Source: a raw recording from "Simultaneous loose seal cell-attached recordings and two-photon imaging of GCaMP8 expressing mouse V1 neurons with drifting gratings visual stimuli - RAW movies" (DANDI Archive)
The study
Layer 2/3 neurons of mouse primary visual cortex express a calcium sensor delivered by AAV (synapsin promoter). Cell bodies and neuropil are imaged by two-photon microscopy while a loose-seal pipette records one neuron's action potentials, to test how quickly and reliably sensor fluorescence reports them.

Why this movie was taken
It is one of many recordings comparing sensors, not chosen for what it shows. The lightly anaesthetized male mouse (479115) expresses jGCaMP8m, which brightens as calcium rises. Depth is about 94 µm. Top panel: fluorescence; bottom: dF/F of the same field, against each pixel's 25th percentile in the clip, from -15.5% (black) to +55% (white). The recorded putative pyramidal neuron is about 41% from the left and 67% from the top of each panel. Full-field gratings (1 Hz) were shown at 1.8-3.8 s (225 deg), 5.8-7.8 (315), 9.8-11.8 (315), 13.8-15.8 (360), 17.8-19.8 (45), 21.8-23.8 (315), 25.8-27.8 (135) and 29.8-31.8 (180). The excerpt lasts 32.8 s; 20 raw frames (122 Hz) are averaged per frame, about 0.16 s, blurring fast events. Pixels are 0.42 µm. Smoothed; no motion or bleaching correction.

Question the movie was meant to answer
Does fluorescence in the recorded neuron, other cells or neuropil change during the clip, and how does any change relate in time to the gratings and recorded firing?

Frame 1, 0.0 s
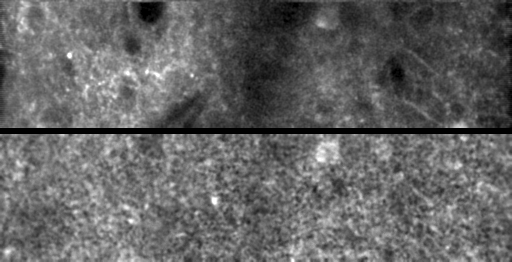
This is layer 2/3 of mouse visual cortex, where pyramidal neurons and interneurons sit in neuropil, a mesh of dendrites, axons and synapses. When a neuron spikes, voltage-gated calcium channels open and calcium enters. jGCaMP8m binds it through its calmodulin domain and brightens, then dims as pumps and exchangers clear the calcium. Neuropil signal pools many fine processes, so it reports local population activity and synaptic input. The gratings will probe orientation- and direction-selective cells, while the pipette listens to one neuron's spikes. The trace is not drawn in the frames, but a list of its spike times accompanies the recording.

The tissue is now in spontaneous activity, 1.8 s before the first grating. One soma right of the midline is already brighter than its own baseline across the cell body, probably after recent spikes. A compact bright spot near the recorded neuron may be an active process or bouton, though a single frame cannot exclude noise. The recorded soma itself does not stand out, and the remaining neuropil shows only grainy fluctuation. Several somata are dim with faint rims, as expected of a sensor largely excluded from the nucleus at low resting calcium. The dark oblique profile that tapers to the recorded soma is almost certainly the loose-seal pipette, which displaces labelled tissue. The dark round profiles are probably blood vessels, and the broad dim band is perhaps the shadow of one lying above. Thin, straight processes on the right are probably dendrites or axons.

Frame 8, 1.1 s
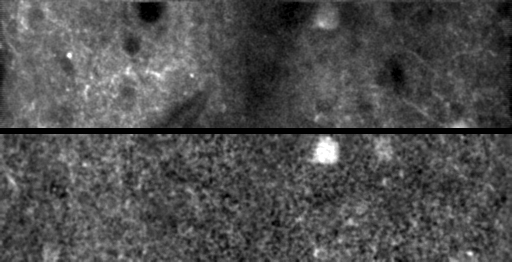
The local network is active without a grating: the soma right of the midline raises its calcium further, climbing steadily from a modest elevation to a whole-cell peak at about 1.1 s, nearly 50 percentage points of dF/F above the surrounding neuropil. Renewed or continued spiking probably loads calcium faster than it is cleared, since jGCaMP8m would otherwise fade substantially over this time. A neighbouring soma farther right rises more weakly and stays up, perhaps with fewer spikes or less of its cell body in focus.

Neuropil brightens broadly around 0.3 s, then declines below its starting level by 1.1 s. This could be a brief, shared burst of synaptic activity, as occurs under light anaesthesia. The field stays in register sideways to within about 0.1 µm, so lateral movement does not explain it, and the oblique extension of the active soma at 0.3 s is probably an adjoining process or cell. The recorded neuron shows no clear rise in dF/F, and no spike is listed for it; its rim fades together with the surrounding neuropil. The compact spot near it was gone by 0.2 s, so it remains unconfirmed as an active process.

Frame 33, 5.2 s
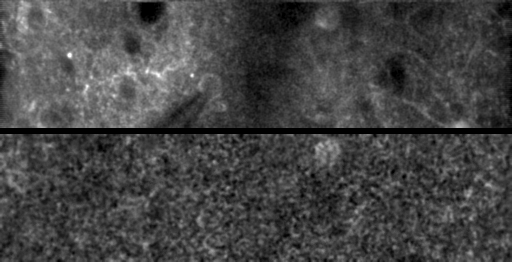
The two active somata have begun to clear their calcium before the first grating starts. The brighter one declines from 1.3 s, has lost more than half of its peak by 1.8 s and is near baseline by 2.8 s, while its weaker neighbour fades too. Spiking has probably slowed or stopped, so extrusion and buffering outpace entry. A brief bump in the brighter cell at 2.1 s, 0.3 s after onset, could be a few spikes to the 225° grating, but it is small and the signal spreads beyond the soma outline.

Neuropil brightens across the field by 2.5 s, fades by 3.0 s with the grating still on, and is lowest at 3.8 s. That suits a transient visually evoked input that adapts, but one trial cannot exclude a spontaneous burst. Neuropil then rises again at 4.1-4.9 s with no stimulus, through an offset response or a spontaneous upswing. A spot on the bright branched process stays raised from about 2.3 to 4.4 s, spanning most of the grating and outlasting it, perhaps a bouton or spine driven by this direction. A short process right of the midline flares at 4.1-4.3 s, probably a dendritic segment.

By 5.2 s the brighter soma rises modestly again without a stimulus, probably from spontaneous spikes. The recorded neuron's interior stays quiet, and no spike is listed for it.

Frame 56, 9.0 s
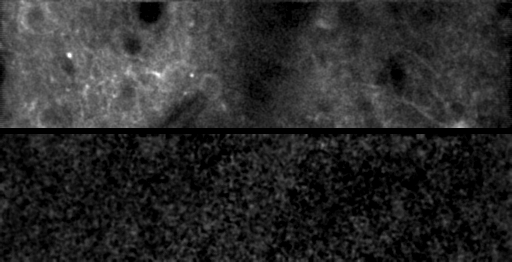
The neuropil is already active when the first 315° grating arrives, so little of its signal can be assigned to the stimulus. Its calcium rises again by 5.4 s, before onset, and during the grating it runs only a few percentage points of dF/F above the preceding level, up to 7.2 s. It sags at 7.4-7.5 s, recovers briefly at 7.7 s and declines after offset. Summed visually driven synaptic input and spiking may contribute, riding on a spontaneous upswing.

Just before onset, at 5.6-5.7 s, the short process right of the midline that flared at 4.1 s flares again, and a patch nearer the lower edge rises with it, probably local dendritic or somatic calcium. The previously active soma stays slightly raised to about 5.9 s and then clears despite the stimulus, so it shows no response to 315°. The recorded neuron keeps a dim interior and a visible rim, with no distinct rise and no listed spike.

From 8.7 s dF/F falls abruptly below baseline almost everywhere, and it is lowest at 9.0 s. The neuropil falls more than somata or the brightest puncta, which favours a quiet network with lower neuropil calcium. The puncta dim a little too, so some optical change may contribute, and the fall should not be read as inhibition.

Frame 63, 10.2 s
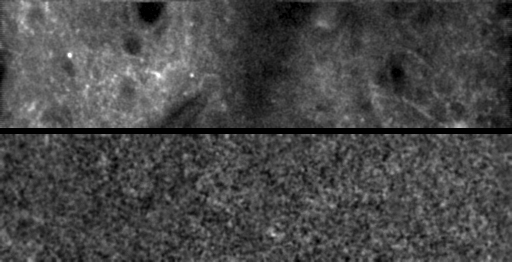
The neuropil raises its calcium soon after the second 315° grating begins. It stays below baseline, with small fluctuations, from 9.0 to 9.8 s, so the earlier drop was not a single-frame glitch. dF/F then rises across the field by 10.0 s and further by 10.2 s, about 0.2-0.4 s after onset. Because this rise starts from a quiet level, it fits visually driven synaptic input and spiking better than the first 315° response did. A spontaneous network upswing, or a reversal of whatever optical change deepened the low, remains possible.

No cell body rises clearly above the surrounding neuropil, including the soma that was active earlier. The recorded neuron shows no whole-cell rise; a small spot beside it at 10.0 s is gone by 10.2 s, so it does not establish firing. A punctum near the right edge is raised from 9.3 s, strongest at 9.8 s and absent by 10.2 s, perhaps a bouton or spine active before the grating.

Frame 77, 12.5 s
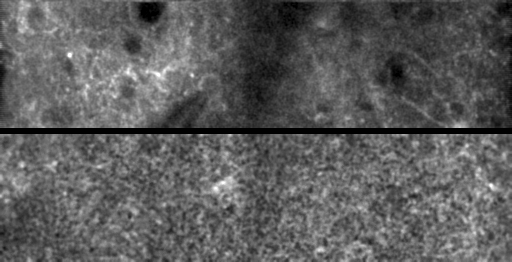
The neuropil holds its raised calcium through most of the second 315° grating, then lets it go before offset. dF/F climbs to a plateau by about 10.5 s, strongest on the left at 10.7 s and on the right at 11.2 s, and is down near its baseline by 11.6 s with the grating still on. Synaptic depression and recruited inhibition probably curb such responses, while jGCaMP8m clears fast enough to show the decline. This response is easier to separate from background than the first 315° trial, because the network was quiet beforehand.

Neuropil rises slightly by 12.1 s and strongly across the field by 12.3-12.5 s, about 0.5-0.7 s after offset. An offset response or a spontaneous upswing could produce this. Fine processes and soma rims brighten together, as they would if calcium rose in many of them, though a small change of focus cannot be excluded. A patch above the recorded neuron brightens from 12.3 s too, perhaps a process of an active cell. The recorded soma shows no whole-cell rise, and the earlier active soma stays quiet. A spot just above the recorded neuron flares at 10.7 s, in the same place as at 0.0 and 10.0 s, so it is probably a bouton or spine that is active in brief events.

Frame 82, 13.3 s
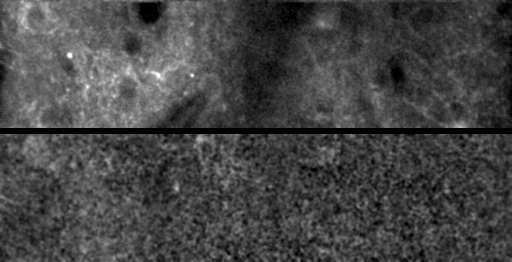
The neuropil's calcium signal subsides in the gap before the 360° grating. dF/F stays high at 12.6 s, eases by 13.0 s and drops across most of the field by 13.1-13.3 s, still about 0.5 s before onset, first and most deeply on the right. Ending network activity with rapid calcium clearance could explain this. The field stays in register and the brightest puncta hold their level while the neuropil falls, so an optical change is a weaker explanation.

A short process near the right edge stays raised from 12.5 to 13.0 s and is almost gone by 13.1 s, where a similar signal appeared in the first seconds and again at 4.8-5.9 s. It is probably a bouton or dendritic segment that takes part in the network upswings.

A soma at the upper left stands out from the falling neuropil at 13.1-13.3 s, perhaps after a few spontaneous spikes. The patch above the recorded neuron fades, and that neuron's soma shows no distinct rise.

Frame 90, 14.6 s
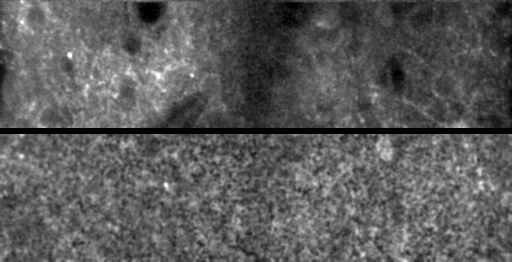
The neuropil raises its calcium early in the 360° grating, probably as visually driven synaptic input and spiking spread through the local network. dF/F stays low at 13.4-13.9 s, lifts slightly by 14.1 s, about 0.3 s after onset, then rises strongly by 14.4 s and further by 14.6 s. Starting from a quiet level, this resembles the second 315° response.

The soma that was the weaker of the two active neighbours at 1.1 s brightens faintly at 14.1 s and stands above the surrounding neuropil by 14.4-14.6 s. It is probably spiking to the grating, though one trial cannot establish its tuning. Its stronger neighbour is modestly raised at 13.8 s, around onset, but fades by 13.9 s. A short segment flares at 13.9 s and is fading by 14.1 s, perhaps a dendritic or axonal calcium transient, while puncta near the right edge stay raised at 14.4-14.6 s. The spot just above the recorded neuron flares for one frame at 14.3 s, as it did at 10.0 and 10.7 s. The recorded neuron shows no distinct somatic rise.

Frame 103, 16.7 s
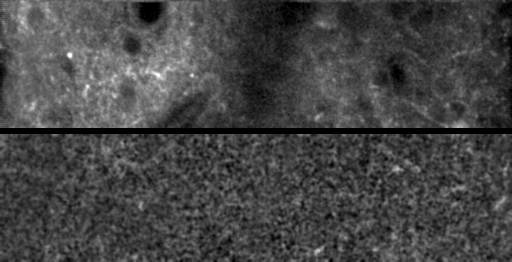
The neuropil reaches its largest calcium signal of the 360° grating at 14.8-14.9 s, about 1 s after onset. Its dF/F then falls steeply by 15.1-15.3 s and lower by 15.9 s, so this response adapts faster than the second 315° plateau. After a rebound at 16.2 s, about 0.4 s after offset, it drops across the field by 16.7 s, probably as the network quiets.

The soma right of the midline brightens modestly at 14.9 s, perhaps with a few spikes, and has faded by 15.3 s. A soma-sized patch near the lower edge flares with it and is still bright at 15.1 s. The soma near the upper edge dims by 15.4 s, then rises modestly at 15.6-15.9 s. This might reflect spiking paced by the 1 Hz grating, though two peaks cannot establish it. The short process right of the midline that flared at 4.1 and 5.6 s flares twice more, at 15.4 and 15.9 s. Its repeats in one place make an active dendritic segment more likely than noise.

The spot just above the recorded neuron flares again at 15.7 s, with a weak remainder at 15.9 s. The soma itself shows no distinct rise.

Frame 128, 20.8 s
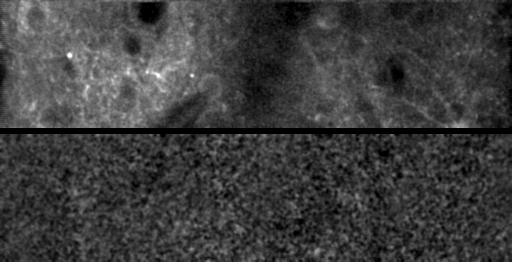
A soma near the upper-left edge fills with calcium across the whole cell at 18.0 s, about 0.2 s after the 45° grating begins, and is back near background by the next frame, at 18.2 s. It probably fired a brief burst, perhaps to the grating's onset, then cleared its calcium within the fast decay expected of jGCaMP8m. One trial cannot separate this from chance spontaneous spiking.

The neuropil had already risen and fallen once at 17.5-17.9 s, before onset, when the short process right of the midline also flared. It then rises from 18.0 s, first on the right, peaks modestly at about 18.5 s and is lower by 19.2 s with the grating still on. Because this barely exceeds the spontaneous upswing, visual drive is less certain here than for the 360° grating. A spot near the upper-right edge stays raised over 18.2-20.0 s, perhaps a bouton or dendritic segment. The spot on the branched process that was raised during the 225° grating is raised again, mostly from 18.4 to 20.3 s. As 45° is the opposite direction along the same axis, it may be an orientation-selective bouton or spine, though it also rose briefly before onset.

After offset, thin processes left of the recorded neuron brighten at 20.2 s and are gone by 20.8 s, through a calcium transient or a focus shift. The neuropil is then at its lowest of this interval. The recorded soma shows no distinct rise.

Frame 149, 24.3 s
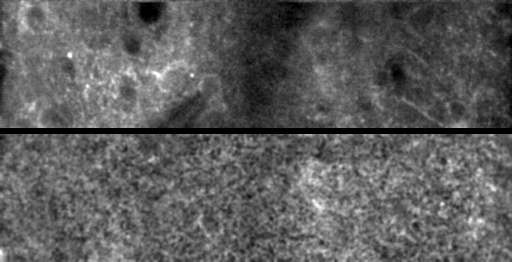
The neuropil answers this third 315° grating promptly but briefly, so the population response varies between repeats, probably with network state. Its calcium falls to a low from 21.0 to 21.8 s, begins to lift at 22.0 s, 0.2 s after onset, and peaks by 22.1-22.3 s, a climb of about 13 percentage points of dF/F. It is back below baseline by 22.6 s and stays near or below baseline to 23.6 s. The second 315° grating started from a similar quiet level and gave a similar rise, but held it for about a second longer.

Small structures are active against this quiet background. A patch toward the upper right brightens at 22.0 s and is gone by 22.6 s, perhaps a few spikes in a cell or dendrite. The short process right of the midline flares once more at 23.6 s, with an oblique process nearer the upper edge, probably local dendritic or axonal calcium transients.

Neuropil rises from 24.1 s and is strong across the field by 24.3 s, 0.5 s after offset, strongest on the right, much as after the second 315° trial. An offset response or spontaneous upswing is possible. The recorded neuron's rim rises no more than the surrounding neuropil, so firing is not shown.

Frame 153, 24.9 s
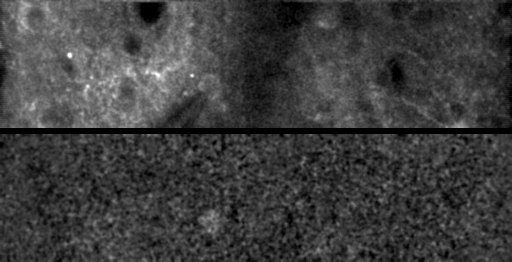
The recorded neuron now gives its first clear somatic calcium transient, and the pipette recording lists three action potentials at 24.4 s, its only spikes in the clip. Its cytoplasm brightens as a strong ring at 24.4 s, to about 50% dF/F against 11% in the neuropil. The excess over neuropil halves in about 0.2 s, and only a faint residue is left by 24.8-24.9 s. Neighbouring somata show no comparable jump, so refocusing cannot explain it. The fast rise and fall fits voltage-gated entry followed by buffering and extrusion. The centre is dimmer at the peak, as expected if the nucleus holds little sensor, then matches the ring by 24.6 s and outlasts it, perhaps from slower nuclear calcium or out-of-focus cytoplasm.

The spikes come about 0.6 s after grating offset. Neuropil calcium was already rising by 24.1 s, before the burst, so the cell was probably recruited by a spontaneous upswing or offset response. Neuropil stays high to 24.6 s, then falls across the field by 24.9 s, as the shared activity probably ends. Two puncta at 24.6 s last one frame, too brief to identify as boutons.

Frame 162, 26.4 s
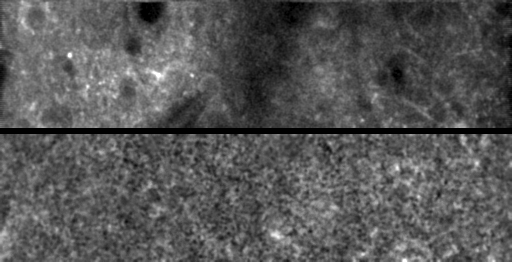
The recorded neuron finishes clearing its calcium while the network falls quiet, then the 135° grating probably re-engages the local population. A weak, cell-filling residue persists in its soma through 25.3-25.4 s and is nearly gone by 25.6 s, about 1.2 s after the peak. This tail outlasts the initial fall, perhaps through slow clearance from the nucleus or out-of-focus cytoplasm; no late spikes are listed to sustain it. The soma does not rise again by 26.4 s.

Neuropil stays at its low through 25.1-25.8 s, just before onset, lifts by 25.9 s and climbs to 26.4 s, strongest on the right, resembling earlier visual responses from a quiet state.

At 25.9 s, within about 0.1 s of onset, the upper-left soma that was active at 18.0 s brightens again, and it has faded by 26.2 s. It probably spiked briefly, for the second time close to a grating's onset, though the directions differ and two events could be chance. Three thin processes also flare in that frame alone, through dendritic or axonal calcium or a focus shift. A spot right of the midline, near the lower edge, rises at 26.2 s and strengthens at 26.4 s, perhaps an active dendritic segment.

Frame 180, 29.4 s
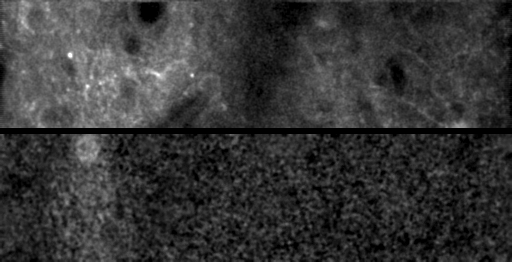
The upper-left soma gives its strongest calcium transient so far with no grating on. It fills across the whole cell at 29.0 s, peaks at 29.2 s at about 40 percentage points of dF/F above the neuropil, and has fallen to roughly half of that by 29.4 s, probably after a spontaneous burst of spikes. Its earlier events at 18.0 and 25.9 s came near grating onsets, so this one weakens the case that onsets drive it. A faint straight band appears below it at the same time and may be local neuropil activity or optical.

Before that, neuropil peaks at 26.7 s, 0.9 s into the 135° grating, and is lower by 27.9 s, just after offset, so this response also adapts. It rebounds across the field at 28.2 s, about 0.4 s after offset, as after the second and third 315° trials, which modestly favours an offset-triggered network upswing. It falls again by 28.9 s and is below baseline at 29.4 s, probably through network quiet.

A small spot right of the midline, near the lower edge, peaks at 26.4 and 27.4 s and is low between. It may be a dendrite or bouton following the 1 Hz grating, though two cycles cannot establish that. The short process that flared repeatedly before flares at 27.6 s. One spot at the upper right persists to 27.9 s. The recorded neuron shows no rise.

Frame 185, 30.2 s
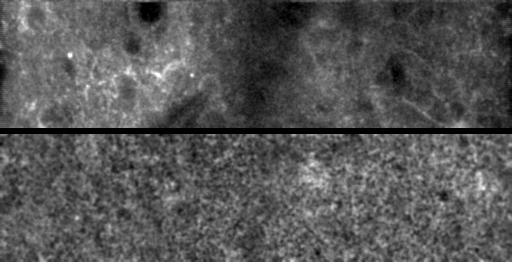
The local population moves from quiet into an apparent response to the 180° grating. Neuropil dF/F is low through 29.8 s, lifts slightly by 30.0 s and rises strongly by 30.2 s, about 0.4 s after onset and strongest on the right. This delay and quiet starting state match earlier trials, favouring visually driven synaptic input and spiking.

Before the grating, the upper-left soma goes on clearing the load left by its 29.2 s peak, unevenly: it is dimmer at 29.5 s, stands out slightly more at 29.7 s and is nearly gone by 30.0 s, perhaps after a few additional spikes. The soma right of the midline that was strongly active at 1.1 s rises weakly at 29.5-29.7 s and fades by 29.8 s, perhaps with a few spontaneous spikes. The broad band is gone by 29.7 s, its origin unresolved.

At 30.2 s a patch below that second soma and a short process near the right edge brighten, perhaps through local dendritic or axonal calcium. The recorded neuron shows no distinct rise.

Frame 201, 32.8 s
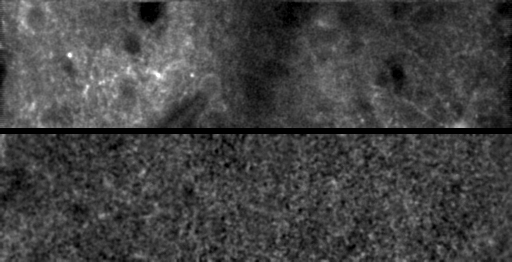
The 180° grating drives the strongest neuropil calcium of this interval, with one peak at 30.3 s and another at 31.0-31.2 s, about 0.5 and 1.3 s after onset. It then eases by 31.6 s with the stimulus still on, most clearly on the left, again consistent with adaptation. A modest signal survives offset through 32.3 s before the whole field returns to about its baseline at 32.6-32.8 s, as the network quiets.

The short process noted near the right edge is part of a longer, beaded one, probably an axon with boutons or a spiny dendrite. Its calcium extends along it by 30.7 s, stays high to 31.5 s, breaks up by 32.0 s and fades by 32.5 s. It was also raised, more weakly, during the 360° grating, the opposite direction along the same axis, so it may be orientation-selective.

Two soma-sized patches flare once each: one below the process's level at 30.3 s, and one nearer the lower right at 32.0-32.3 s, peaking at 32.1 s, just after offset. Both are about 11 by 9 µm, so they are probably cell bodies after brief spiking.

At 31.3 s the spot just above the recorded neuron flares again, and at 31.5 s a diffuse patch brightens at the cell's edge. The soma shows no ring like that at 24.4 s and no spike is listed. That earlier event, between gratings, remains its only clear transient.

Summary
In layer 2/3, spikes open voltage-gated calcium channels in single neurons, and jGCaMP8m brightens until buffering and extrusion lower calcium again. Neuropil pools this signal over many dendrites and axons. The network was active before any grating: one soma right of the midline was already raised at 0.0 s, peaked at about 1.1 s and was near baseline by 2.8 s. Neuropil rose within about 0.2-0.7 s of most grating onsets and usually faded before or near offset, probably through synaptic depression and inhibition. The rise was large in five of eight trials (second and third 315°, 360°, 135°, 180°) and small for 225°, the first 315° and 45°. Neuropil also rose after some offsets, as at 4.3, 12.5 and 24.3 s. An upper-left soma flared at 18.0 and 25.9 s near onsets, and most strongly at 29.2 s without a stimulus. The recorded neuron stayed quiet until 24.4 s, when it fired three spikes and its cytoplasm brightened as a ring, then cleared by about 25.6 s. Field-wide lows, as at 9.0 and 21.8 s, fit a quiet network; a small optical change cannot be excluded.

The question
The movie, with its spike list, mostly answers it. The recorded neuron's fluorescence clearly changes once, at 24.4 s, in the frame matching its only listed burst of three spikes, 0.6 s after the third 315° grating ended. Its rim reaches about 50% dF/F, and the excess over neuropil halves in about 0.2 s. It shows no grating response and no comparable transient without listed spikes. The clip holds no isolated single spike, so it cannot test single-spike detection. Other cells change around gratings (14.4-14.6, 18.0 s) and without them (0.0-1.8, 29.0-29.8 s). Neuropil repeatedly rises after onset, most convincingly from quiet at 10.0-11.2, 14.1-14.9, 22.0-22.3, 25.9-26.7 and 30.0-31.2 s. Averaged over the eight trials, this rise exceeds chance for such a fluctuating signal (p about 0.002). The field shifts sideways by no more than about 0.1 µm, so lateral movement is not the cause; focus and bleaching remain uncorrected.

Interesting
1. The recorded neuron's burst came about 0.3 s into a field-wide neuropil upswing, which followed a grating's offset. In other mouse V1 recordings, neuropil activity is coherent across the field, more so under light anaesthesia (PMC5519560). An offset response or a spontaneous upswing could have recruited the cell. Confidence that offsets trigger such rises is low: they were clear after three of eight offsets, the mean effect is not beyond chance (p about 0.2), and in two other recordings of this dataset neuropil mostly fell after offset. Many repeats, blank trials and simultaneous local field potential would test it.

2. Three 315° gratings gave different neuropil responses: little above an already active level, then a rise from quiet held for about a second, then an equally prompt rise lost within half a second. Network state under light anaesthesia may gate the duration of visual input. Confidence is moderate that the signals differed, low on cause. Sorting many trials by pre-stimulus field potential, in anaesthetized and awake mice, would test it.

3. Two fine structures followed grating axis. A spot on the branched process was raised during 225° and 45° and in no other grating on average; a beaded process near the right edge was strong at 180° and weaker at 360°. They may be orientation-selective axons, spines or dendrites. Confidence is low to moderate, with one trial per direction and some activity outside gratings. Repeated directions, volumetric imaging and a structural marker would establish their tuning and identity.

